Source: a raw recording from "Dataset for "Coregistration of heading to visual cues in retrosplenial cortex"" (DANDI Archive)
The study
Awake mice are head-fixed under a two-photon microscope in a round, air-floated chamber with visual cues on its wall. Heading relative to the wall can be changed by a motor, by the mouse's paws, or by turning the mouse. The authors ask how retrosplenial cortex aligns the sense of heading with visual landmarks.

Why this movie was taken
It is one of many recordings, here with a wall pattern (stars and bars) repeating every 180 degrees, from the first motor-rotation block, lit according to the protocol. Male mouse SKKS088 expresses GCaMP6s in excitatory neurons (Slc17a7-Cre); brightening reports calcium rises from firing. Single fluorescence panel, 1.36 µm per pixel (about 650 µm across), 150 frames, 0.4 s apart, 0 to 59.6 s (10 frames/s raw as in the paper; the file states about 20). Each frame averages 4 raw frames, so brief events are blurred; it is a central crop, reduced and lightly smoothed. Sideways motion was corrected, focus shifts and bleaching were not. Contrast is fixed; orientation may be rotated or mirrored. Logged heading is 181 degrees throughout, so no turn is recorded in this excerpt; whether the chamber was still or the log had stopped is not stated. Cue positions were not recorded.

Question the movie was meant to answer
How does activity of individual retrosplenial neurons relate to heading when the surrounding visual pattern is repeated?

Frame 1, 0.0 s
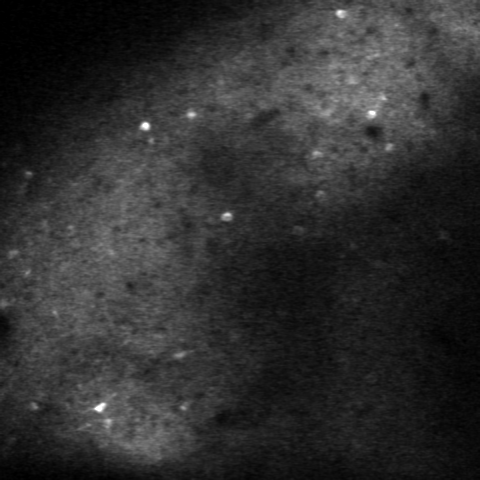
Retrosplenial cortex, on the medial wall and dorsal surface of the mouse brain, receives visual input and head-direction signals from the anterior thalamus; in other work, some of its cells fire for particular headings and others for landmarks. A wall pattern that repeats every 180 degrees makes two opposite headings look alike, so a landmark-driven cell should fire at both, while a cell following an internal compass should choose one. Logged heading stays at 181 degrees here, so this excerpt can show ongoing activity at one logged heading but cannot measure tuning.

Excitatory neurons carry GCaMP6s, which brightens when spikes let calcium in and fades over a second or more, so the signal lags and smooths firing. At the start only about a dozen somata stand out, consistent with sparse firing, though a steadily bright cell may simply hold much indicator or be unhealthy. The brightest, angular cell in the close-up extends thin processes, probably dendrites, with a dimmer neighbour beside it. Between somata, the diffuse glow is neuropil, the pooled signal of dendrites and axons; small dark holes are probably unlabelled or quiet somata, and larger voids probably vessels. The broad dim region probably reflects overlying vessels or tissue curvature, so its darkness does not demonstrate silence.

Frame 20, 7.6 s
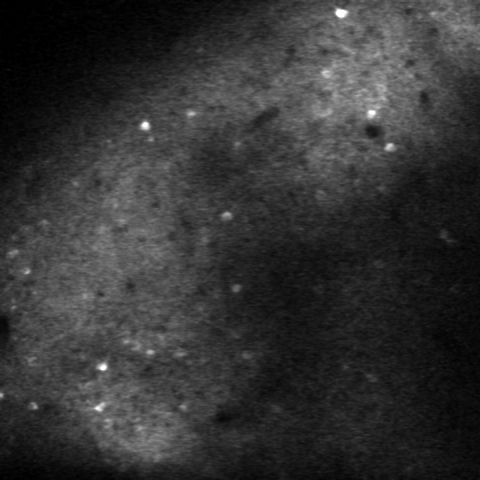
The retrosplenial population probably fires in brief shared bursts while logged heading stays constant. Neuropil, the pooled signal of dendrites and axons, rises by about a fifth at 2.0 s and again at 3.2 s, and many somata brighten with it, including the angular and elongated cells. Most then fade over the next three to four seconds, as GCaMP6s would once spiking eases.

Some cells depart from this shared pattern. A round soma above the angular cell is inconspicuous through 2.8 s, visible by 3.6 s and brightest from 7.2 to 7.6 s, well after the bursts; renewed or continuing spiking would explain this, since GCaMP6s sums calcium from successive spikes. A soma between it and the elongated cell peaks near 5.2 s and then dims, so the two do not share a time course. A distant neuron at the far edge of the bright tissue brightens by 2.0 s and stays bright, suggesting sustained firing.

The angular cell's outline shrinks as the round soma rises, so a small focus shift may contribute. With no logged turn, internal state, movement or unlogged visual input could each be driving these cells.

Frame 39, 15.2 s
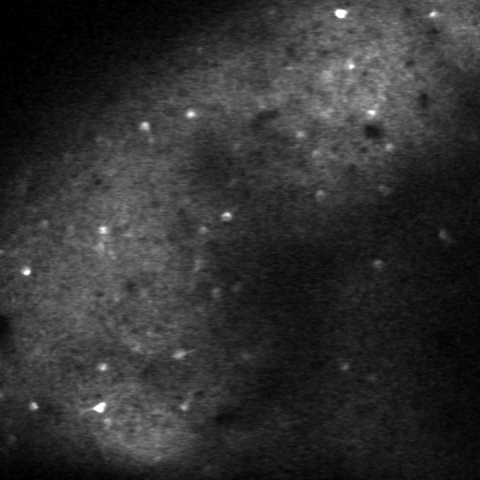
Two bouts of shared activity, separated by about four quiet seconds, probably dominate this interval. Neuropil brightens by up to about a fifth from 7.6 to 8.4 s and again from 14.4 s, and the angular cell, the elongated cell and the neuron at the margin of the dim region brighten with it. At the first bout about three times as many somata gain signal as lose it, whereas a pure focus shift should lose roughly as many as it gains. Between the bouts these cells fade over about four seconds, as GCaMP6s does when firing eases.

A small movement of the brain in depth probably accompanies each bout, perhaps as the mouse shifts posture or walks. The angular cell shrinks until 14.0 s and regains its process within about 0.8 s, while the soma below the round dark void tends to do the reverse. The round soma above the angular cell also opposes it, but builds from 9.6 to 13.6 s and then fades gradually, so its own firing is at least as likely.

One soma well above the angular cell is the clearest new responder: near background through 14.0 s, it rises from 14.4 s and stays clear at 15.2 s, when its neighbour, brightest near 9.6 s, is faint. A bright soma near the upper tissue edge loses almost half its signal between 9.6 and 13.2 s and only partly recovers. Such unsynchronised changes at one logged heading suggest that heading alone does not set these cells' activity.

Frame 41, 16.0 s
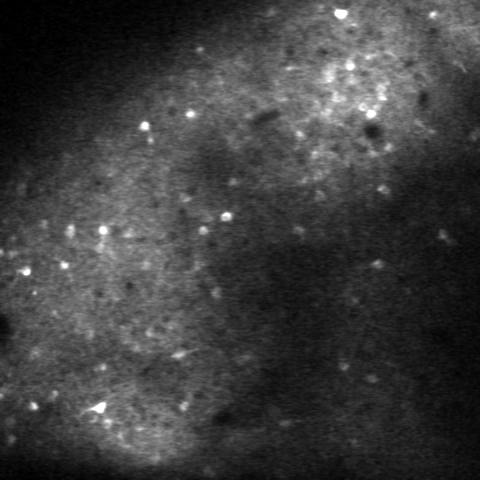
A broad group of retrosplenial neurons probably fires nearly together here, in the strongest shared rise so far. Some somata rise modestly by 15.6 s, and most of the increase follows by 16.0 s, when neuropil stands about a third above its 15.2 s level; this is fast enough for GCaMP6s reporting a burst of spikes. Around the round void, several somata and the neuropil between them brighten, as expected if local cells and their dendrites and axons are active together. Far away, a soma in the tissue above the angular cell goes from inconspicuous at 15.6 s to bright at 16.0 s.

The round soma above the angular cell does not join in, so the rise is not the same in every cell. Refocusing may add a little, but the pattern of unlabelled gaps hardly changes and the angular cell, elongated cell and major voids stay in view, so a depth shift alone is a poor explanation for such broad brightening. The area outside the tissue stays dark, arguing against stray chamber light. With logged heading unchanged, a movement, arousal or lighting change could be the shared drive; none is recorded here.

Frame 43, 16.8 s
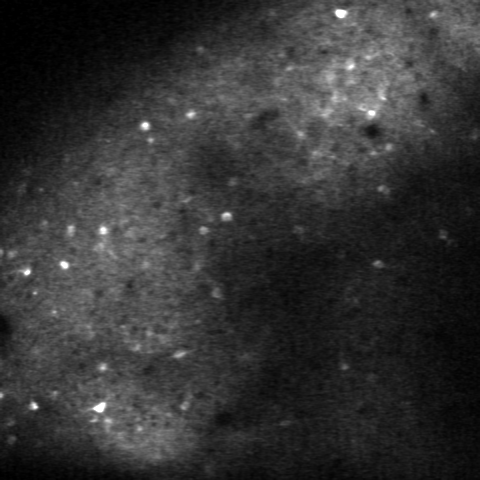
The broad activity is brief, and calcium is already clearing. Neuropil falls by nearly a fifth between 16.0 and 16.8 s, somata around the round void dim with it, and the ring-shaped cell beside the brightest soma is now faint. GCaMP6s can begin to fade this soon after spiking stops, and fine processes such as the angular cell's sink back toward the glow as they dim. The major voids keep their contrast, so nothing here requires a new focal plane, although a small depth shift cannot be excluded.

One neuron farther above the angular cell, near the tissue's side, follows a different course: it rises again to 16.4 s and stays bright at 16.8 s while most of its neighbours fade. More spikes, or a larger burst that clears more slowly, would explain this. With logged heading unchanged, none of this implies tuning.

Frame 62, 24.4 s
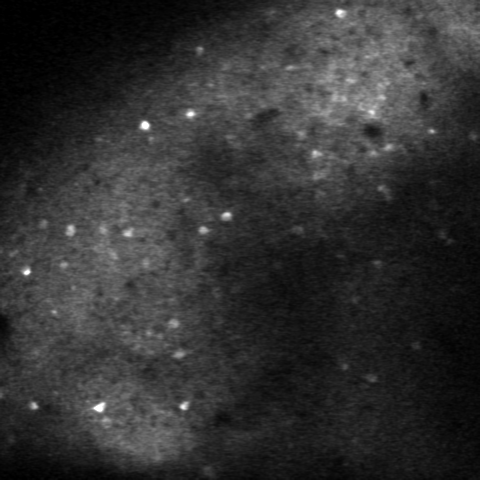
Neurons lit by the earlier burst are mostly clearing calcium, while others start to fire. The side neuron that brightened by 16.4 s halves over roughly three to four seconds, with small rebounds, and the bright soma well above the angular cell halves in about two and a half, smooth declines that suit GCaMP6s after a burst with a few later spikes. The round soma above the angular cell also fades gradually, to a faint level by about 20.8 s.

Meanwhile a soma just above the elongated cell builds in steps from about 20 s and is clear by 22 to 24 s, as repeated spiking would produce. A slow drift in depth may add to this turnover, but the gaps between cells change little.

At 23.6 s the whole tissue brightens by about a quarter for a moment. One soma well above the angular cell rises with it from a lower level at 23.2 s, but stays high at 24.0 s when the surrounding neuropil has fallen back, and remains clear at 24.4 s. It probably fired more strongly than its neighbours. With logged heading unchanged, the response says nothing about tuning.

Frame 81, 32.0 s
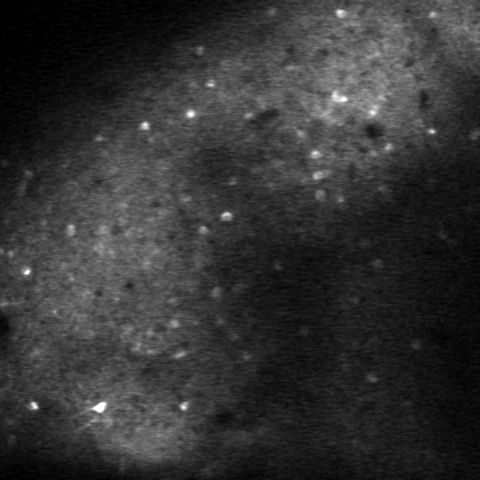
The retrosplenial population probably fires in a run of brief shared bursts. Neuropil and many somata brighten together near 24.8, 26.4, 28.0, 29.6 and 31.2 s, each time rising by roughly 15 to 25% within a frame or two and then falling back. The unlabelled gaps look the same at the peaks and between them, so activity explains these rises better than focus does.

On top of this, individual neurons begin firing at different times. In an adjoining pair of somata above the round void, neither cell stands out at 28.8 s; one jumps at 29.6 s and holds while neuropil falls, and its partner joins clearly only at 31.2 s. GCaMP6s responding to repeated spikes would do this. Another soma near the upper tissue edge is faint until 30.8 s and clear by 31.2 s.

Several somata lower in the bright tissue rise and fall with the shared bursts, growing stronger from 26.4 s, so they probably receive the same drive. Depth may still shift slightly, since the angular cell's fine processes vary. Logged heading is unchanged, so these time courses show no tuning.

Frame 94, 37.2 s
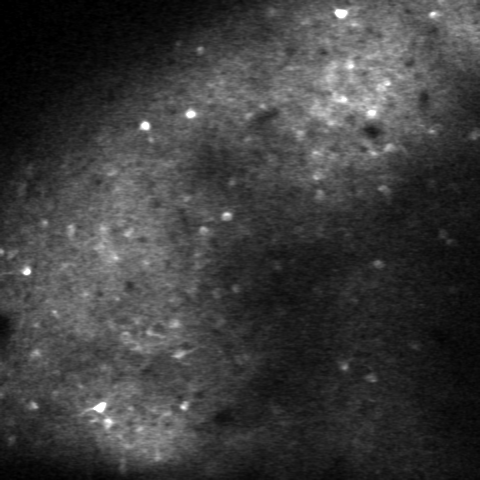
Many retrosplenial neurons probably fire together at the end of this interval, after about four quiet seconds. Between 36.4 and 37.2 s neuropil rises by about a third, and the soma directly above the round void, the bright soma near the upper tissue edge and many others brighten, far more than dim. Those two somata exceed their 32.0 s levels, which favours new calcium over simply returning to the same plane.

The earlier fading fits GCaMP6s clearing once the bursts stop: the brighter cell of the adjoining pair declines until about 35.6 s, and the somata below it fade alongside. One cell goes the other way. A soma beside the angular cell brightens from 34.4 s as the angular cell shrinks, and is still bright at 37.2 s after the angular cell regains its process; a plane swap should have removed it, so it probably fired. The angular cell's change of outline still suggests a small depth shift.

Only one of the adjoining pair clearly returns. Movement or arousal could drive both the activity and the shift; in other work, visual responses of cortical pyramidal neurons increase during locomotion (PMC5030095), and motor behaviour displaces the brain under the microscope (PMC7318612). Logged heading did not change.

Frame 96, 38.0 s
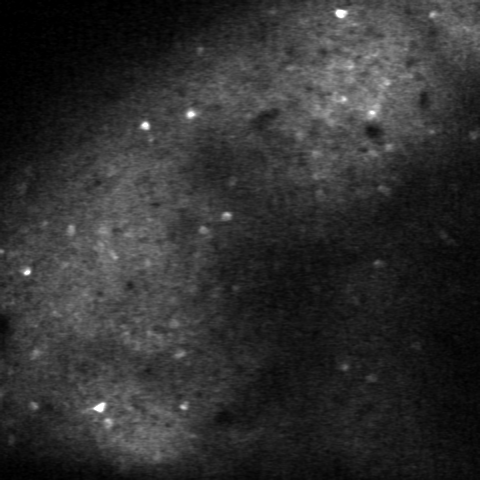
The population burst is brief, and calcium falls quickly across the tissue. Neuropil loses about a quarter of its signal between 37.2 and 38.0 s, and somata throughout the field dim with it; the angular and elongated cells and the neuron at the far edge beside the bright tissue lose most of their visible processes as these sink into the glow. The soma beside the angular cell fades strongly as well. This repeats the sequence from 16.0 to 16.8 s, a fast shared rise followed by a fall within a second, as expected of short bursts reported by GCaMP6s.

The voids keep their size and contrast within measurement scatter, so a depth shift is not needed to explain the loss, though a small one could accompany it. The soma directly above the round void stays prominent while nearby neuropil fades more, as slowly clearing calcium or continued spiking would allow. Logged heading is unchanged, so this gives no evidence of tuning.

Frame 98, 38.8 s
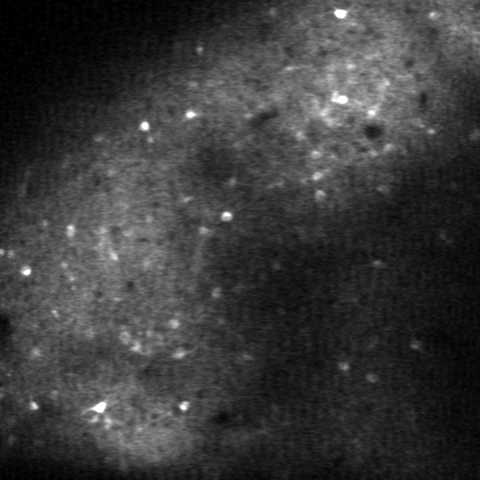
A second shared burst probably follows the first by about 1.6 s, and an adjoining pair of retrosplenial neurons above the round void fires strongly within it. Neuropil across the tissue rises by about a fifth to a quarter between 38.0 and 38.8 s. At 38.0 s only one of the pair is clear; by 38.8 s its signal is up by nearly half and its partner's by about 70%, well beyond the neuropil beside them, and one is among the brightest cells in the field. The soma directly above the void barely changes, so neither a uniform refocus nor a uniform brightening explains the pair's rise. Stepwise brightening over 0.8 s fits GCaMP6s summing calcium from several spikes.

Elsewhere the angular cell's processes reappear and scattered somata emerge far from the pair, as a shared drive would produce. Some tissue movement may add to this. Two bursts within two seconds echo the spacing seen before 32.0 s, so the population may tend to fire in runs. Logged heading is unchanged, so the pair's response does not reveal tuning.

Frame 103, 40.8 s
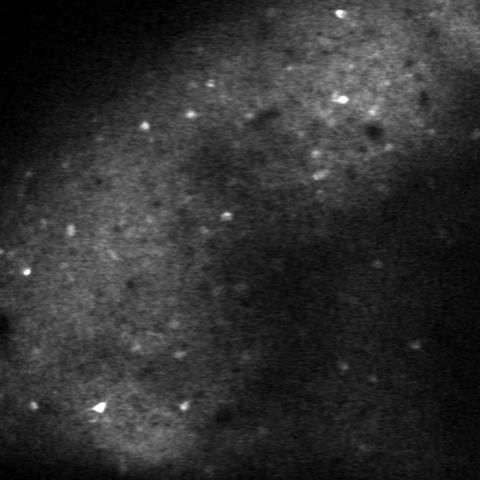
The population is mostly quieting, while one retrosplenial neuron probably begins to fire. This soma, between the elongated void and the tissue's outer edge, is not distinct at 39.6 s, appears at 40.0 s and is clear at 40.4 s. It mostly holds at 40.8 s while the surrounding neuropil dims, as GCaMP6s would after a few spikes. A small soma at the end of the elongated void also emerges, so a slight change of plane is not excluded.

Elsewhere, many somata and the neuropil fade, including the lowest soma in the bright tissue, which declines steadily from 38.8 s, and the one directly above the round void. Slow calcium clearance fits. The decline is interrupted by a smaller shared rise at 40.0 s, after a dip at 39.6 s. In the adjoining pair, the smaller cell follows this dip and return, so it probably shares the drive; its partner stays bright, consistent with lingering calcium or continued firing. Logged heading is unchanged, so activity again varies without a recorded turn.

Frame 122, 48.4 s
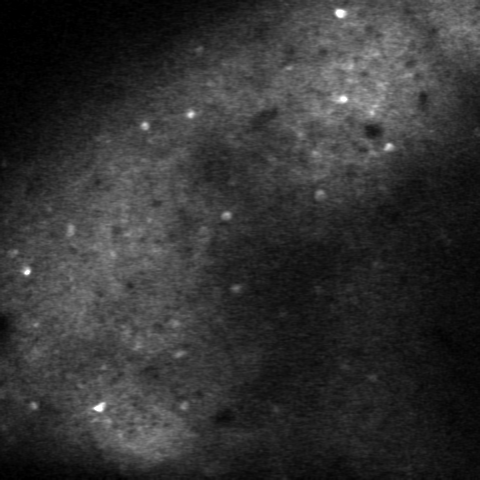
The population probably fires another run of brief shared bursts, while a few neurons follow their own course. Neuropil and many somata brighten near 42.0, 43.6, 44.8 and 46.0 s, dim between, and fade by 47.2 s. Processes of the angular cell and of the pair's brighter cell come and go with these bursts, as they would if their calcium rose and fell with the rest.

The best case of separate spiking is a soma above the pair: inconspicuous at 42.0 s although the field was bright then, it jumps at 43.6 s, stays bright through 46.0 s and has largely faded by 48.4 s. The neuron that emerged near 40.0 s peaks at 42.0 s and reaches a lower level with each later burst, consistent with calcium clearing.

Below the round void, one elongated-looking soma fades after 46.0 s while a separate round soma just beneath it rises between 47.2 and 48.4 s. The soma beside the void brightens too. These late rises come while the rest is quiet, so firing and a small depth shift cannot be separated there. Logged heading is unchanged.

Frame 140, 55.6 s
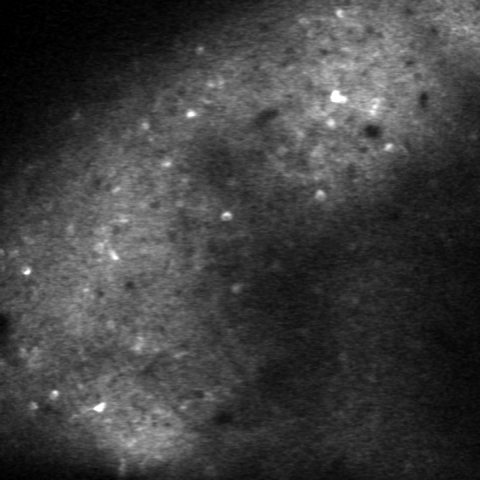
One of the adjoining retrosplenial neurons above the round void starts firing again, and the interval ends in a large shared burst. That cell is not distinct at 49.6 s, rises at 50.0 s and is as bright as its partner by 50.4 s; it is still distinct when the surrounding tissue dims at 52.0 and 54.4 s. Refreshed GCaMP6s calcium from repeated spikes would explain that persistence. By 55.6 s it outshines its partner.

Neuropil and scattered somata brighten together near 48.8, 50.0, 52.8 and, most strongly, from 54.8 to 55.6 s, when the glow rises by 35 to 50% within 0.8 s. Several somata that were near background at 54.4 s light up with this last burst, including one beside the angular cell and one between the pair and the void. Most cells' processes wax and wane with the bursts.

A change of plane probably adds to the final burst: the gaps between cells alter more than at earlier bursts, and the soma on the angular cell's opposite side does not join in. The bright soma near the upper tissue edge has dimmed by 54.4 s and recovers little, consistent with calcium clearing or leaving the plane. Logged heading is unchanged, so none of this shows tuning.

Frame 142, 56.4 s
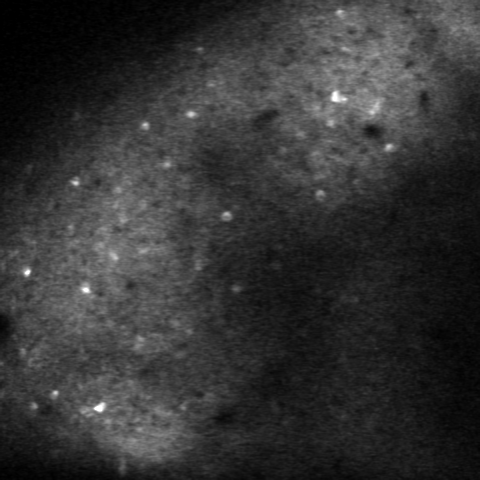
A few retrosplenial neurons probably fire in the tissue well above the angular cell, while the wider population dims. One soma there is only emerging at 55.6 s, bright by 56.0 s and remains bright at 56.4 s. Another, farther above toward the tissue's outer edge, appears weakly at 56.0 s and is clear at 56.4 s. Their staggered rises against fading neuropil fit GCaMP6s reporting separate spiking, or calcium still building after the shared burst. The soma that lit up beside the angular cell holds at 56.0 s and then begins to fade.

Depth still competes as an explanation. The elongated cell shrinks, and the pattern of gaps differs more from the rest of the recording than at most other times. In the adjoining pair above the round void, one cell dims with the neuropil while the other nearly holds, so the pair is no longer changing together. Logged heading is unchanged.

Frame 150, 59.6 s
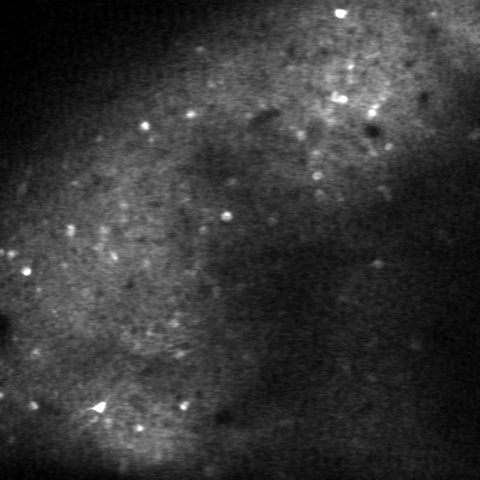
Shared bursts return near 57.2 and 58.4 to 58.8 s, and a few retrosplenial neurons fire strongly within them. The soma directly above the round void is modest at 58.0 s, jumps at 58.4 s and stays bright at 59.2 s while surrounding neuropil dims, as GCaMP6s would after a burst. The soma far above the adjoining pair rises by 56.8 s and stays bright even through the wider dimming at 58.0 s, which suggests sustained firing. A soma on the angular cell's other side, faint before, lights up at 58.8 s.

Cells that lit up between 54.8 and 56.4 s clear their calcium. The two somata well above the angular cell and the one beside it fade gradually, losing half of their rise in roughly one to two seconds, and are faint by the end. That pace fits GCaMP6s decay, and their steady fall through the new bursts suggests they did not fire again. Some change of plane probably accompanies this, since the gaps between cells move back toward their earlier pattern.

The excerpt ends with cells changing at different times under one logged heading. That shows varied activity, but cannot show whether any cell tracks the repeated landmarks or an internal compass.

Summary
Retrosplenial cortex combines head-direction signals with visual landmarks. Here GCaMP6s in excitatory neurons reports spiking as calcium rises that fade over a second or more. The main event is repeated shared activity: neuropil and many somata brighten together in brief bursts, often 1.2 to 1.6 s apart, rising 15 to 50% within about 0.8 s and falling back in a second or so. The largest come near 16.0, 37.2 and 55.6 s, with quieter stretches at about 4 to 7, 10 to 14, 32 to 36 and 53 to 55 s.

On top of this, single cells fired at their own times. One neuron lit at 16.0 s and took seconds to fade; others lit only from about 55 s and halved within one to two seconds. In an adjoining pair above the round void, one cell lit at 29.6 s and its partner at 31.2 s; one stayed bright from 37 s on while its partner rose again at 38.8 and 50.0 s. The soma directly above the void was prominent early, dim at 48.4 s and bright again from 58.4 s.

The brain probably moved slightly in depth as well, most clearly around 55 to 57 s and when the angular cell shrank at 14.0 and 36.4 s. But the unlabelled gaps kept almost the same pattern, and at several onsets far more somata brightened than dimmed, so depth alone does not explain the shared bursts.

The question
Not at all for tuning. Logged heading stays at 181 degrees, so no recorded turn samples the opposite heading, where a landmark-driven cell should fire again and a cell following an internal compass should not. In rats, some retrosplenial cells do take on two-fold tuning in two-fold symmetric surroundings, beside ordinary head-direction cells (PMC9761682). Cue positions are also missing, and an unlogged turn cannot be excluded.

The movie does offer one limited point: if the chamber was still, activity varied at a constant heading. At 48.4 s the soma directly above the round void is dim while one of the pair is bright; at 59.6 s all three are bright. Movement, arousal or a small depth shift could explain this. Another recording of this same field contains one logged turn before its log stops, and brief shared bursts appear in its fixed stretch too. Answering the question needs this field followed through several full rotations.

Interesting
1. The whole field brightened in runs of brief bursts. Locomotion or arousal could drive them and shift the brain too. A less welcome possibility is abnormal synchrony: some GCaMP6 mouse lines show brief cortex-wide events 0.5 to 1 s or more apart, which appear in the mean two-photon signal, although they were rare in the Slc17a7-Cre lines tested (PMC5604087). I am fairly confident that the bursts are real activity, and not confident of the cause. Paw, wheel and pupil recording with a local field potential would separate these, and a calcium-insensitive red marker would measure depth.

2. The adjoining pair became bright repeatedly, sometimes together (31.2 to 32.0 s, 38.8 s, 59.6 s) and sometimes with one cell alone (37.2 and 48.4 s). They could share input yet differ in threshold. Confidence is low to moderate. Fast volumetric imaging with the same red marker would exclude focus.

3. The angular cell stayed very bright almost throughout, dipping at 7.6, 14.0 and 36.4 s. It could fire tonically, hold excess indicator or have poor calcium control. It is clipped at the top of the display range for much of the movie, so its own activity is hard to follow. Confidence is high that it persists and low on the cause. Targeted electrical recording would detect tonic firing, and later staining or repeat imaging would show a filled nucleus or declining health.

